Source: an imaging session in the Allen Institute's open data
# In a novice mouse, visual cortex surges more at a fidget than at the cue it is meant to detect

This mouse was supposed to watch a striped screen and lick when the stripes turned. It had barely learned to. It hardly ran for an hour, but about every five seconds it twitched on its wheel, often trying a lick as well. At these small movements the activity of its primary visual cortex rose about three times as much as at a 90-degree turn of the stripes in stillness.

The stripes were well represented all the same. Each motionless picture kept its own set of neurons active for tens of seconds without fading, and that signal briefly doubled at a fidget. When the picture changed and the mouse did nothing, the whole column of cortex often rang at about four cycles per second. The cortex knew what was on the screen, but the timing of its activity followed the body more closely than the cue.

## The circuit and the experiment

Primary visual cortex receives the retinal image through the thalamus. Layer 4 takes much of that input and passes it up to layer 2/3, whose neurons prefer edges of particular orientations and report to other cortical areas. Above them, layer 1 holds a sparse population of inhibitory neurons among axons from distant regions. Movement is known to influence this circuit strongly (Niell and Stryker, 2010; Stringer and colleagues, 2019; Musall and colleagues, 2019).

The mouse was a 110-day-old male carrying the fast calcium indicator jGCaMP8s, targeted to the cell bodies of excitatory and inhibitory neurons alike. Two-photon imaging followed 1,542 neurons at 9.5 frames per second in eight planes, each 400 µm wide. The planes lay 43 to 309 µm deep, from layer 1 to roughly the top of layer 4. Activity is given here in points, one point being a 1% change in fluorescence (% ΔF/F in the figures). Cell bodies also pick up light from the surrounding mesh of processes, the neuropil. "Strict" values have that surround subtracted in full and are scaled to the cell's total brightness, both of which make them smaller.

At this early stage of training, a stationary grating stays on the screen until one at right angles replaces it. There were 288 such changes, 7 to 62 seconds apart, among two vertical and two horizontal gratings. A lick within a second of a change earned water, and an early lick postponed the change. Leaving aside 16 changes with free water, the mouse hit 57 of 272 (21%). It also licked at 6 of 34 sham changes (18%), so it was close to guessing. It ran for only 59 seconds in all.

All measurements below come from this one session. The mechanisms are interpretations.

## Most of the population surges at a fidget

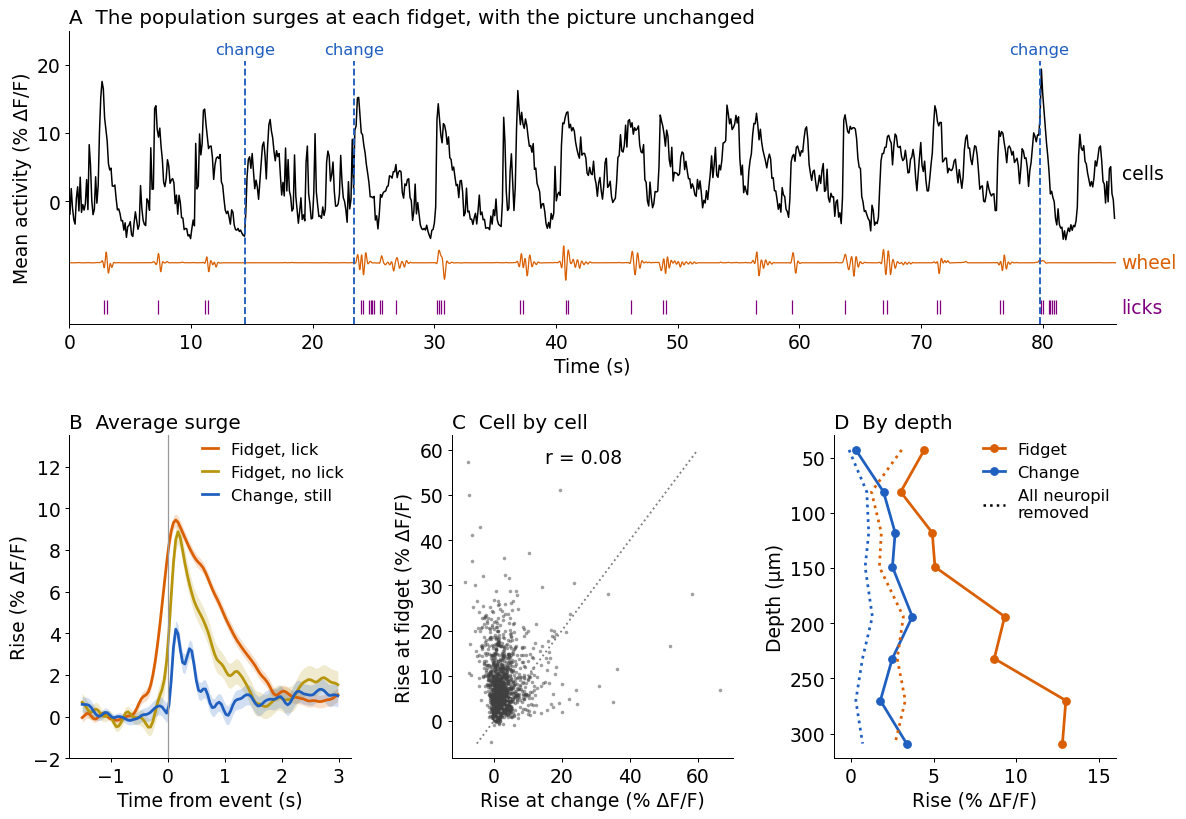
The mouse made 536 fidgets, meaning wheel movements that followed at least 1.5 seconds of rest. A typical one rocked the wheel through less than a centimetre and went nowhere. Of these, 351 fell well away from any change or reward.

At those fidgets the average neuron rose by 7.8 points over half a second (panels A and B). At the 131 grating changes during which the mouse kept still, it rose by 2.6, and across all 288 changes by 4.0. The response to a still change was briefer, so the peaks differed only about twofold. With equal numbers of events, fidgets reliably excited 88% of neurons and still changes excited a third. The strict fractions were 58% and 18%, and the threefold difference in size remained. Wheel movement and licking predicted 32% of the variance in mean activity in held-out stretches of the session. Grating changes, which were rarer, predicted 3%.

Licking was not required, since 76 fidgets without a lick still gave 6.6 points. When a lick did come, the neurons began to rise about 0.3 seconds before the wheel moved. Indeed, about a quarter of the large surges between changes came with no lick or fidget at all. Displacement of the brain is an unlikely explanation. It should dim some cells as it brightens others, yet only 0.1% of cells reliably dimmed at fidgets (2% strictly). The surge also depended on each cell's visual preference, as described below.

The fidget therefore marks the surge without necessarily causing it. The probable source is a signal of arousal or impending movement. In other work, such signals in visual cortex closely follow activity in the visual thalamus (Nestvogel and McCormick, 2022). The early rise and the surges in stillness could also reflect movements of the face or eyes that the wheel misses.

## Fidgets and changes favour different neurons and depths

A neuron's average response to changes said almost nothing about its response to fidgets (correlation 0.08, panel C). This was not measurement noise: the two patterns each repeated between early and late trials, with correlations of 0.83 and 0.91.

Change responses were brief and concentrated. The most responsive tenth of neurons peaked at 18 points about 0.15 seconds after the change and had lost half of that by 0.5 seconds. Fidget responses were larger in neurons with strong, lasting preferences among the gratings (correlation 0.61), though mostly because those neurons had large signals in general. Scaled to each neuron's overall variability, the correlation was 0.24.

The balance shifted with depth (panel D). Changes gave about 2.5 points both in upper layer 2/3 (81–149 µm) and in the two deepest planes (270–309 µm). Fidgets gave 4.6 points above and 12.9 below. Neuropil exaggerates this gradient. The strict values went from 1.7 to 3.0, stepping up between 149 and 194 µm and rising no further. The 45 neurons in layer 1, presumably inhibitory, responded to fidgets with 4.4 points and to changes with only 0.3. Strictly, their fidget response was about as large as that of the deep neurons.

A surge that is stronger in lower layer 2/3 and near layer 4 would fit an input arriving from the thalamus. The layer 1 response may come by a separate route, such as neuromodulatory axons. Both routes are guesses. Either way, a downstream area could tell a change from a fidget by which neurons fired, whereas their summed activity would mislead it.

## A motionless picture does not fade, and it strengthens at fidgets

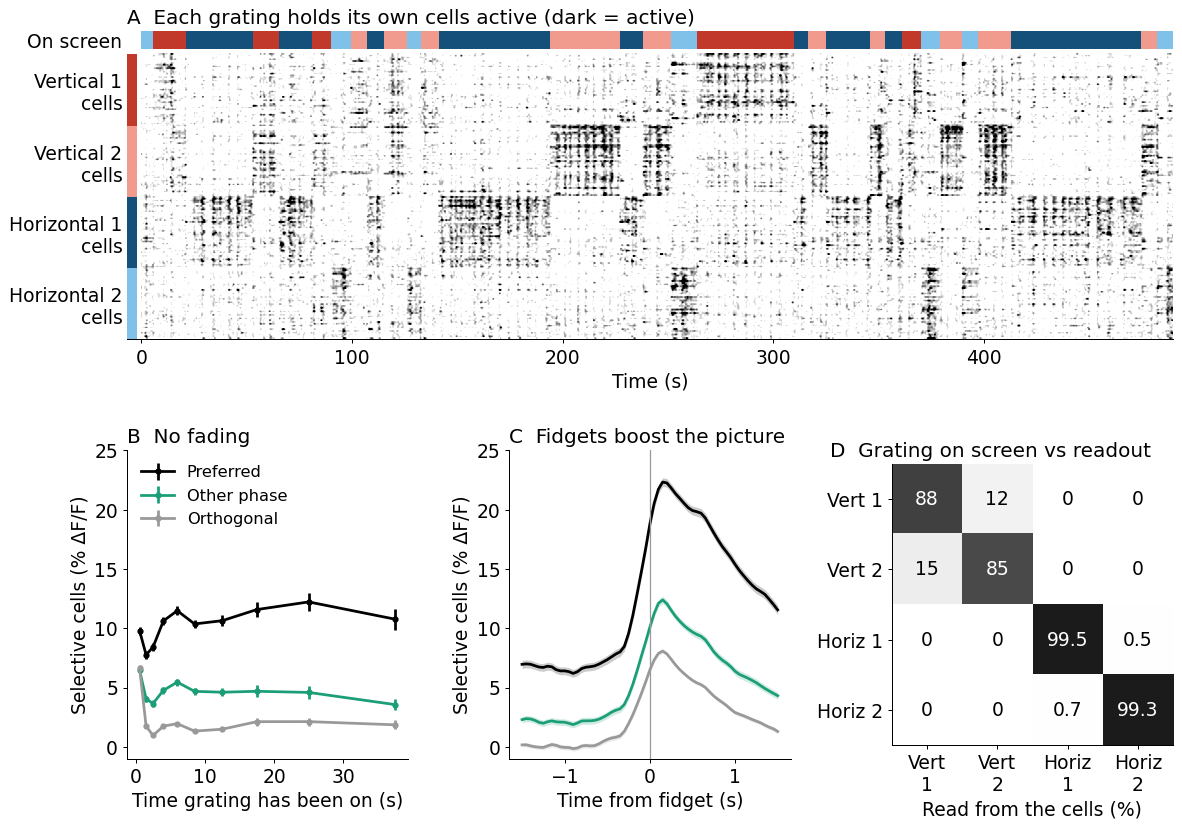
One might expect neurons to adapt to an unchanging image within seconds. Here, 78% of neurons still distinguished among the four gratings 2 to 7 seconds after a change (71% strictly, and almost none with shuffled labels). Many differences were small, but in 21% of neurons the best and worst gratings differed by more than 10 points. Panel A shows 40 of the most selective neurons for each grating, chosen from other parts of the session.

On trials not used to pick them, selective neurons held 10.5 points under their preferred grating at 2 to 7 seconds, and 11.7 points beyond 20 seconds (panel B). Under the orthogonal gratings they stayed near 2. There was likewise no decline within the 22 longest presentations, or when only still moments were counted. From two seconds after a change onward, a readout of the population, trained on other presentations, named the orientation correctly in every one of 5,508 half-second samples.

The lasting activity came in pulses, visible as fine stripes in panel A. At a fidget, selective neurons rose by 14.2 points if their preferred grating was on the screen and by 6.4 if an orthogonal one was (panel C). The gap between the two conditions doubled, from 6.6 to 14.3 points. It also roughly doubled at surges without a fidget. A surge therefore adds a general lift and also restates the current picture more strongly.

Could fidgets simply move the eyes and refresh the retinal image? A sideways glance would hardly alter horizontal stripes, yet the boost was almost as large for them as for vertical ones (12.7 against 15.8 points). Movements of the eyelid or pupil would affect both, however, and remain possible. The picture itself did not need fidgets. After five or more seconds of stillness, selective neurons held 7.8 points for their preferred grating against 1.0 for the orthogonal ones. Even in the lulls between surges, a gap of about 5 points remained.

The simplest account is a steady visual input that keeps matching neurons near firing threshold, so that a shared push yields more spikes from them than from their neighbours. Nonlinearity in the calcium indicator could enlarge this apparent gain.

## Neurons tell horizontal gratings apart better than vertical ones

The two gratings of each orientation are 180-degree rotations of one another, which presumably exchanges the positions of light and dark bars. This property is called spatial phase. The task never required the mouse to notice it, but many neurons did, and unequally. The two horizontal gratings were distinguished by 40% of neurons, and the two vertical gratings by only 15%.

The population readout identified which horizontal grating was present 99.4% of the time, against 86% for the vertical pair (panel D). Vertical errors came in blocks: of 144 presentations, 64 had none, while 19 were misread at least half the time. During the brief runs, all 38 horizontal samples were read correctly, but only 19 of 40 vertical ones, which is chance.

Sensitivity to phase is the mark of the classical simple cell, which has separate subregions for light and dark. The asymmetry probably comes from the eyes. Head-fixed mice shift their gaze mainly sideways, together with attempted head turns (Meyer, O'Keefe and Poort, 2020). Such a shift slides vertical bars across a neuron's subregions but leaves horizontal bars where they were. Eye position was not available, so this explanation is untested, and the position of the bars over this patch of the visual field could also matter.

## In a still mouse, a change sets the column ringing

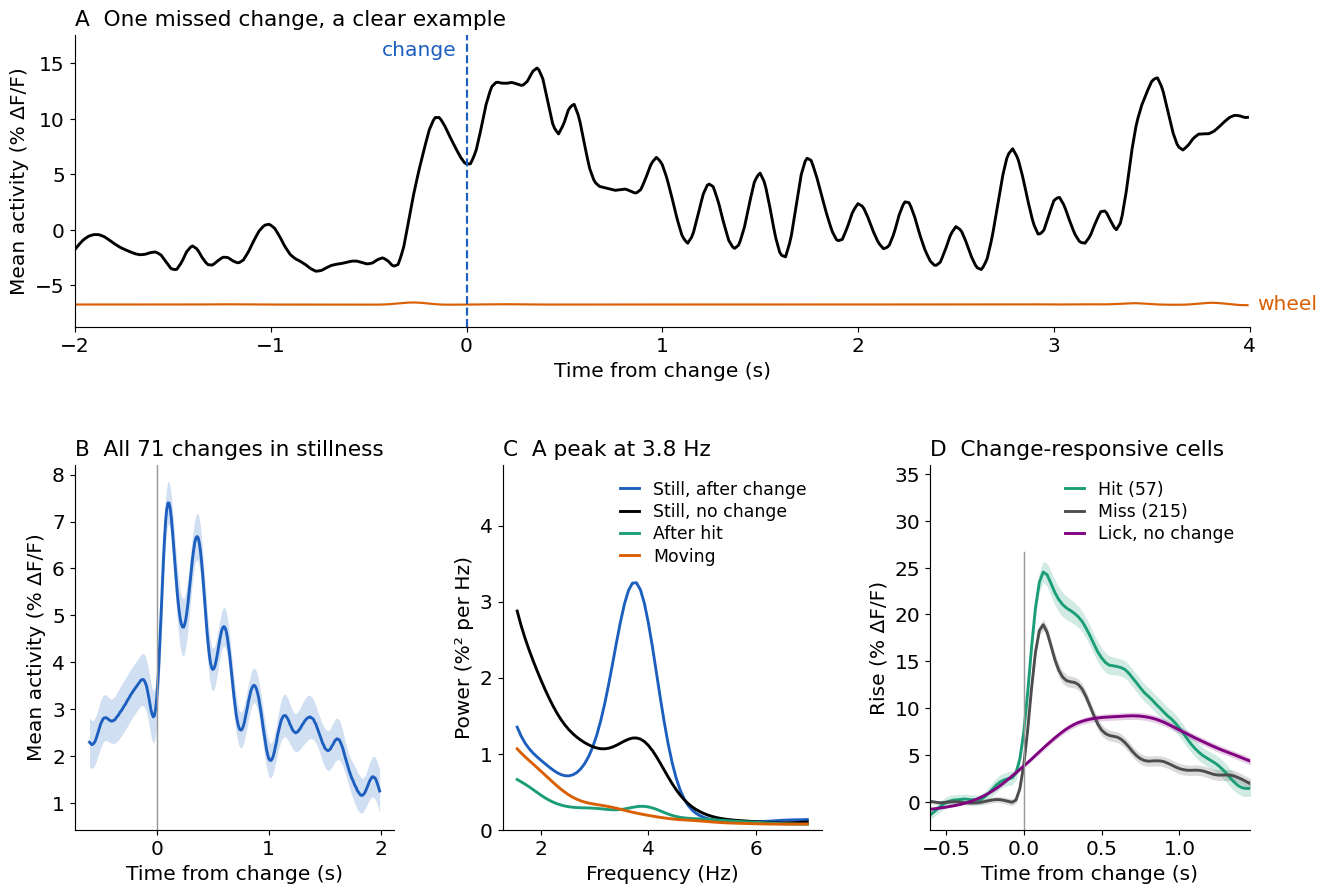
When the mouse stayed still for several seconds around a change, the population responded repeatedly. Across 71 such changes, mean activity peaked at about 0.12, 0.38, 0.61 and 0.88 seconds (panel B). Some single trials rang for about three seconds (panel A). The frequency was 3.8 Hz, well resolved because the planes were sampled in four successive pairs, giving 38 looks at the population per second.

Power near this frequency tripled from just before a change to just after, rising on three quarters of these trials, and reached about twice that of other still periods. The rhythm also appeared unprompted under a steady grating, with five times more power in stillness than during movement. After hits, when the mouse moved and drank, power was about an eighth of that after still changes (panel C).

Nearly every neuron fluctuated weakly in step with the other planes at this frequency, and about 60% did so by the strict measure. All depths peaked within about 20 milliseconds of one another. Several facts argue against breathing or vibration. A visual event set the rhythm's timing, the wheel did not share it, and selective neurons oscillated 1.6 times as strongly under their preferred grating as under an orthogonal one.

This resembles the 3–5 Hz oscillation recorded electrically in mouse visual cortex, which visual stimuli can evoke and which reduces neurons' responsiveness (Einstein and colleagues, 2017). It has been tied to the loop between thalamus and cortex and likened to the human alpha rhythm (Nestvogel and McCormick, 2022). Probably a change kicks that loop into oscillation unless movement interrupts it. Here the rhythm's strength in the preceding two seconds did not predict the neurons' response to a change (correlation −0.01). Nor did it differ between hits and misses (p = 0.31), though that says little in a mouse so close to guessing.

## Missed changes still reach the cortex

Over the hour the mouse largely gave up. Its hit rate fell from 39% in the first third to 10% in the last, and its licks from 817 to 109. The neurons most responsive to changes did not follow. Their response in the first 0.2 seconds was 16.4, 14.8 and 16.6 points in successive thirds. Between half a second and a second after a missed change, the population reported the new orientation correctly 99% of the time.

Hits did differ from misses, but the surge that precedes a lick can account for it. The change-responsive neurons gave 19.3 points early in hits and 15.1 in misses (p = 0.001; panel D above). On hits, however, they were already climbing before the grating changed. Licks made without any change, aligned to match the timing of hits, gave 5 points in the same window, enough to fill the gap. On the 14 hits in which the mouse kept still for the first half second, the response matched that on equally still misses (14.1 against 14.3 points). Nothing here shows that a stronger visual response made the mouse lick.

Over the following half second, the whole population rose by 7.6 points on hits and about 3 on misses. Much of that looked like a fidget laid on top of a visual response. The still-change pattern alone explained 68% of the differences among neurons on hits, and adding the fidget pattern raised this to 85%. The limit on this novice's performance probably lies downstream, in motivation or in linking a visual event to an action.

## Running and a blank screen excite overlapping neurons

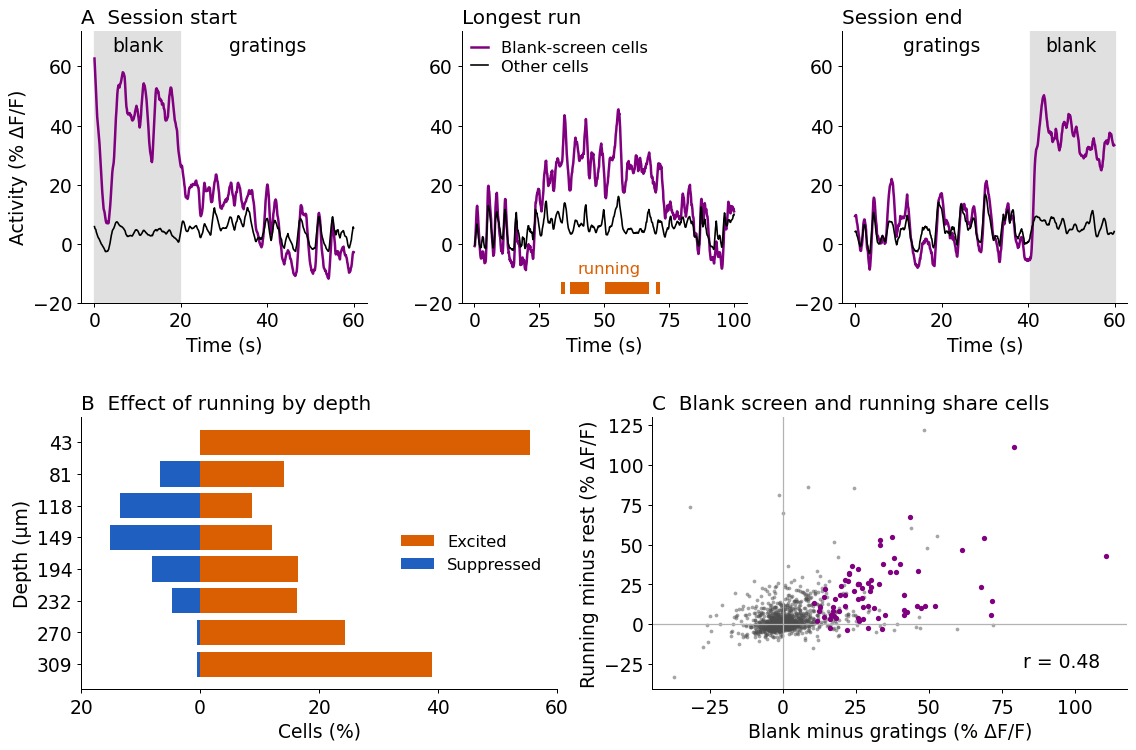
Sustained running, at a slow 6 cm per second, was more selective than fidgeting. Compared with rest under the same grating, it excited 19% of neurons and suppressed 8%, leaving the median neuron nearly unchanged. There were only three episodes, so weak effects would be missed, but the pattern repeated across them (correlations 0.62 to 0.83).

The effect was layered (panel B). Running excited 25 of the 45 layer 1 neurons (17 strictly) and suppressed none. Upper layer 2/3 was divided, with 11% excited and 13% suppressed. In the two deepest planes, 31% were excited and 1% suppressed. Layer 1 neurons could be inhibiting the cells just beneath them, but this recording cannot show that.

For about 20 seconds at each end of the session no grating was shown, presumably leaving the screen blank, and the cortex did not go quiet. Mean activity was 5.0 and 7.7 points, against 4.0 under gratings. In both blank periods, 74 neurons stood more than 10 points above their task average (panel A). Random pairs of equally long task periods typically yielded three such neurons. Running excited 77% of these blank-screen neurons, against 16% of the rest. Across all neurons the two effects correlated at 0.48 (panel C).

VIP interneurons, which inhibit other inhibitory cells, are known to combine activation by running with suppression by high-contrast gratings (Millman and colleagues, 2020). Some of these neurons may be of that type. Yet half lay in the two deepest planes, and the indicator does not reveal cell type, so they may well include excitatory neurons that gratings normally hold down. Arousal could also explain the overlap, since these neurons rose by 17 points during restless spells under gratings, without running. Across the whole population the two blank periods resembled each other only weakly (correlation 0.24).

## Neighbours share fluctuations more than preferences

Once the average response to each grating is set aside, neurons rose and fell together across the whole field. Over half-second intervals, pairs 15–30 µm apart correlated at 0.15, and pairs more than 300 µm apart still at 0.12 (strictly, 0.09 and 0.05). Depth mattered more. Among laterally close pairs, correlation fell from 0.14 within a plane to 0.08 across 170 µm or more.

Orientation preferences were thoroughly mixed. Selective neurons in different planes, within 50 µm of each other laterally, preferred the same orientation 51% of the time, against 50% by chance. Shared preference nevertheless added coupling: 0.16 for neurons preferring the same grating, against 0.12 for those preferring orthogonal ones. A trace of this remained on the blank screen, at 0.053 against 0.042, a small difference that exceeded all 500 shuffles.

This is what one would expect if a broad input tied to the animal's state fell on interleaved groups of neurons, each bound by common input or mutual connections. In this mouse the grating chose which group was active, and surges that usually came with movement did much to decide when and how strongly. Whether training later shifts that balance toward the cue is a question that one early session cannot answer.

